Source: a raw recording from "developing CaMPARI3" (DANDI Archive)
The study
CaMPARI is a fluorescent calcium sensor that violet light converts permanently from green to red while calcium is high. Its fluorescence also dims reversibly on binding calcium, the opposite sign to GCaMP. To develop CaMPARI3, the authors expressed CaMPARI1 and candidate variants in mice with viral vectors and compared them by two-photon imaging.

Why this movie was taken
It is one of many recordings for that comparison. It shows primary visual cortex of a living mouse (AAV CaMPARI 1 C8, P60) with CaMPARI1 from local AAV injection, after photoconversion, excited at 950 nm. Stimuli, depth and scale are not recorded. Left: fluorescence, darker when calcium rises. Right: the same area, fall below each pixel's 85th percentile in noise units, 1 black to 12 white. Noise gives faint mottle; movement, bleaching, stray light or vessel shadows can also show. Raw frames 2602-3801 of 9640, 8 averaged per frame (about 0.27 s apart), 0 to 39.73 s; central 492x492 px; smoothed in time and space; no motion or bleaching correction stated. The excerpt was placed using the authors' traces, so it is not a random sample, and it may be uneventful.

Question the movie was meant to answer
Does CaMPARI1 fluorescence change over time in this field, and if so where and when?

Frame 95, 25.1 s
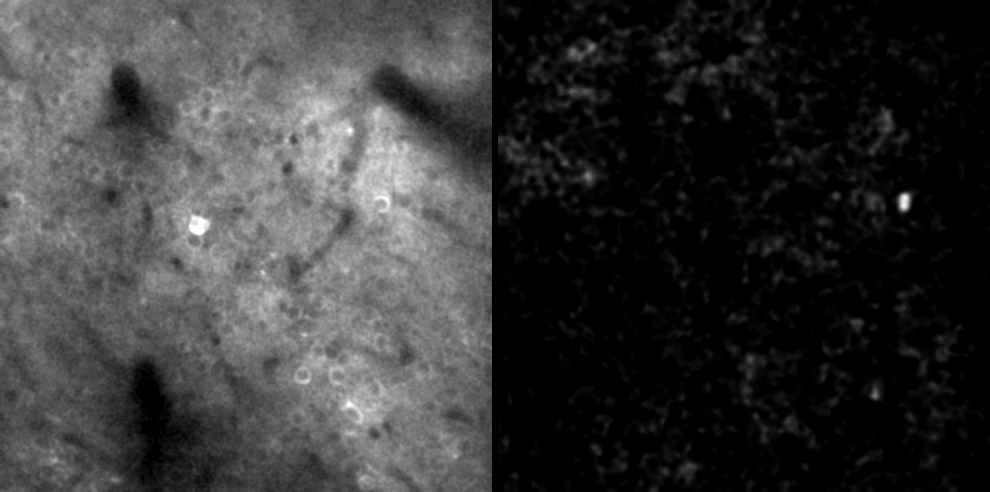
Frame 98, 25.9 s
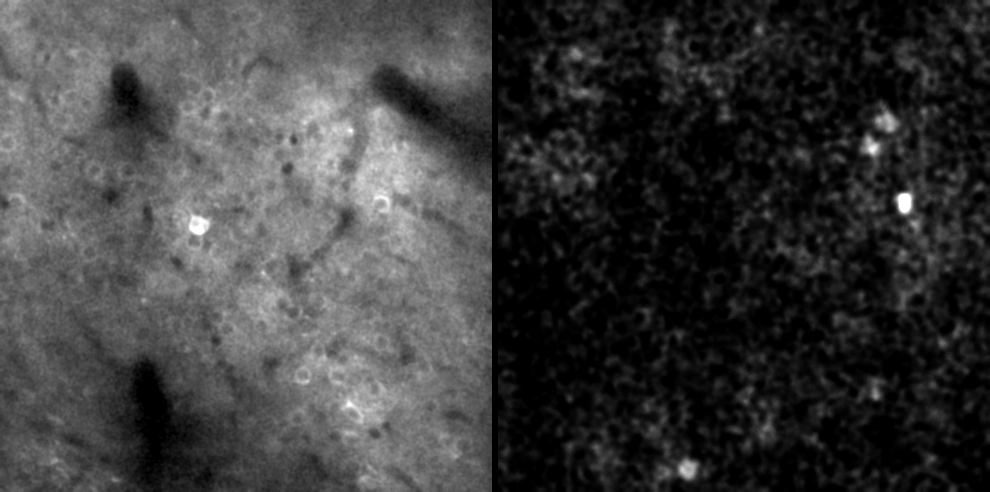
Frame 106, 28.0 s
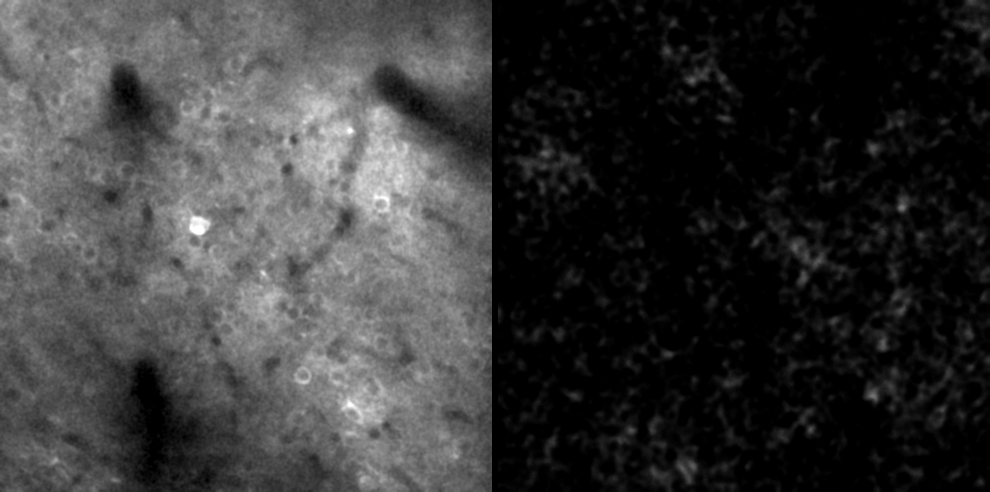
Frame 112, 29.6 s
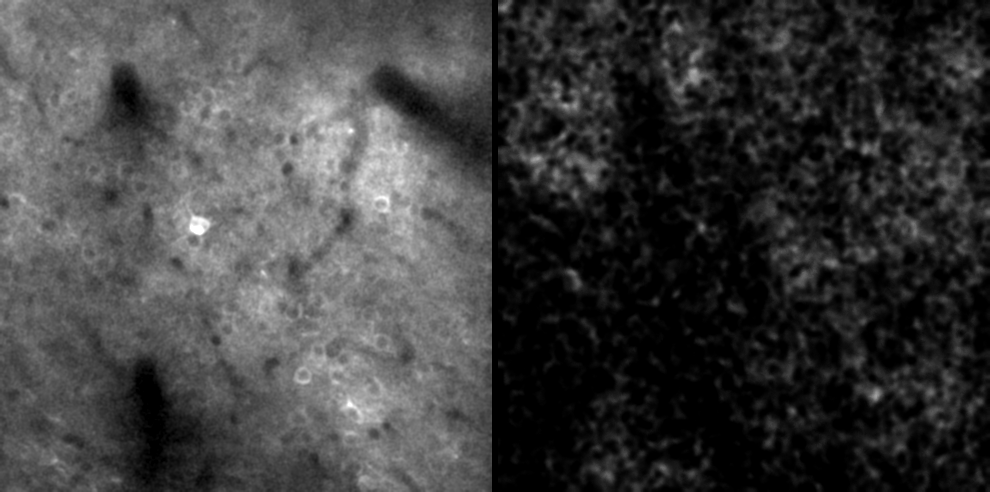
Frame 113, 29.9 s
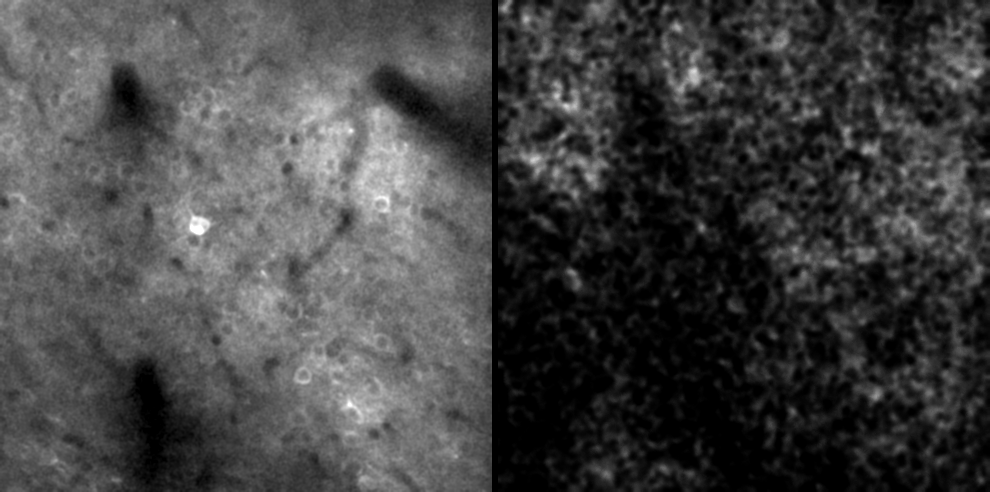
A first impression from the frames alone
The best calcium event decays faster than the quoted sensor off-rate predicts. The noted depths (about 12% at 26.1 s, 9% at 26.9 s, 7% at 27.2 s, 3 to 4% at 28.0 s) imply an average decay of roughly 0.6 per second, and a decay that steepens with time. A single-exponential release at 0.29 per second would leave about 7% at 28.0 s. So the purified-protein rate does not by itself explain the tail. Either the sensor releases calcium faster at body temperature or in cells, or the visible dimming follows another step, or background subtraction shortens the tail. The slow early part could mean that calcium entry continued after the peak began, or simply reflect temporal smoothing.

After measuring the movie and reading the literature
Calcium sensor recovers faster in living brain
In recordings from living mouse brain, 12 of 20 deep activity dips of a calcium sensor recovered clearly faster than the published test-tube rate, which body temperature and conditions inside cells could explain, although neither was tested.

What cannot be tested here comes first: the cause. Brain temperature, resting calcium, spikes and the exact construct are unknown, and the unsmoothed 30 Hz recording was not available.

What is seen is one neuron, beside the bright ring, dimming sharply at 24.5-29 s. CaMPARI1 dims when it binds calcium, so its recovery reports loss of calcium from the sensor. The first reader claimed that recovery is faster than the purified-protein rate of 0.29 per second.

The pixels bear this out. The dip is confined to one cell, with at most 0.32 px of lateral movement. After subtracting nearby tissue it is 14.2% deep at 26.1 s and 4.5% at 28.0 s; a 0.29 per second decay would leave about 8%. The shortfall is four points, against a noise spread of one. The unsubtracted trace falls as fast. Smoothing and frame averaging were built into a model, which gave 0.91 per second (0.63-1.61); none of 40 simulated 0.29 per second copies exceeded 0.47. The excerpt was chosen for its clear dip, which selects depth rather than recovery rate.

The early steepening is explained by a plateau of about 1.5-2 s followed by release. A two-step release fits equally well, so the movie does not choose.

Beyond this cell the pattern is common, not universal. Taking all 20 dips of at least 11.5% in six movies, 12 recovered faster than 95% of injected 0.29 per second events, in this movie and four of the five others. Five more were above 0.29 but undecided, one was slower and two did not recover within the clip. The fifth movie shows no clear case. Injected 0.29 and 0.8 per second events came back at medians of 0.29 and 0.83, so the method separates them. In a stricter set that includes shallower dips, only 8 of 27 were individually clear.

The likeliest reason is ordinary. The CaMPARI2 paper, the nearest known work, gives 0.29 for purified CaMPARI1 and says relative unbinding rates in neurons differed from stopped flow. GCaMP relatives decay two to five times faster at 37 than at 20 °C, which would turn 0.29 into 0.58-1.45. Relaxing to resting rather than zero calcium should add to this (inference). A faster variant in the virus remains possible.

So the observation is confirmed, and the limited interpretation, that the purified rate alone does not explain this tail, is supported. All that is left as new is a rough in vivo rate, which an unavailable CaMPARI3 paper may already contain.

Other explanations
1. Faster CaMPARI variant in the virus (about 0.15). For: CaMPARI1_W391F-V398L releases four times faster and a CaMPARI1 zebrafish line carries it. Against: the record says only 'CaMPARI 1'; a related cortical study used Addgene 100832, sequence not checked. Cannot be tested here. 
2. Background subtraction shortens the tail (under 0.05). Against: with none, the average rate is 0.67 /s. 
3. Smoothing or frame averaging (under 0.03). Against: modelled; 0.29 /s copies return at most 0.47. 
4. Movement or focus (under 0.05). Against: lateral shift at most 0.32 px and dip confined to one cell. Axial movement not excluded. 
5. Event selection (for the repeats only). Against: with no shape exclusion 12 of 20 stay clear; 84 injected 0.29 /s events came back with median 0.29, 5-95% 0.21-0.51, in the 73 passing. 
6. Prolonged calcium entry explains the flat early part but only slows decay. 
7. Multi-step release: not separable; per-step rate would be 1.35-1.5 /s, overall still faster than 0.29.

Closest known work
Nearest: PMC6202339 (opened in part: abstract, results, discussion, part of Methods). Same: CaMPARI1 koff 0.29 ± 0.017 /s, and unbinding also followed in cultured neurons (Supplementary Fig. 6, not seen), said to differ from stopped flow. Differs: culture; its mouse cortex traces are CaMPARI2. Left as new: only a rough CaMPARI1 recovery rate in mouse cortex. 
PMC5138832 (opened, passages): GCaMP decay 2-5 times faster at 37 than 20 °C; same principle, different sensor. 
PMC6422079 (opened, passages): red calmodulin sensors at 37 °C, multi-step off-kinetics; different sensors. 
PMC7982875 (opened, passages): dimming of soluble CaMPARI variants after spikes in slices (the Fig. 1C-D captions suggest dimming curves); no decay rate in passages read. 
PMC9871923 (opened, passages): CaMPARI1 against CaMPARI2 in mouse V1, photoconversion; no decay rate found. 
PMC10570384 (opened, passages): CaMPARI2 in mouse; no dimming kinetics found.

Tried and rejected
Measurements against the reading, or undecided: 
- Stricter selection kept 27 dips of at least 8%; 23 fitted above 0.29 /s and 4 below (0.28, 0.28, 0.19, 0.11). Only 8 had a noise interval wholly above that of simulated 0.29 /s events, plus a ninth stuck at the 10 /s fit limit and not trusted. 
- rec_15977349's best dip fits 0.39 /s, not distinguishable from 0.29; its other deep dip never recovered to 30% within the clip. 
- One deep dip in rec_15977367 fits 0.09 /s, with a rebound. 
- Injected 0.29 /s events exceed 0.45 in 11% of cases, so a single fit near 0.45 proves nothing. 
- The second dip in the main movie (y466 x190) fits 0.97 but its interval overlaps 0.29 /s simulations. 
- The lower part of the cell recovers slightly later than the top; noise or a small shift is possible; not pursued. 
Tried without removing the excess: subtraction 0-1.3, three backgrounds, two baselines; smoothing 0.3-0.5 s, four windows, one or two release steps.

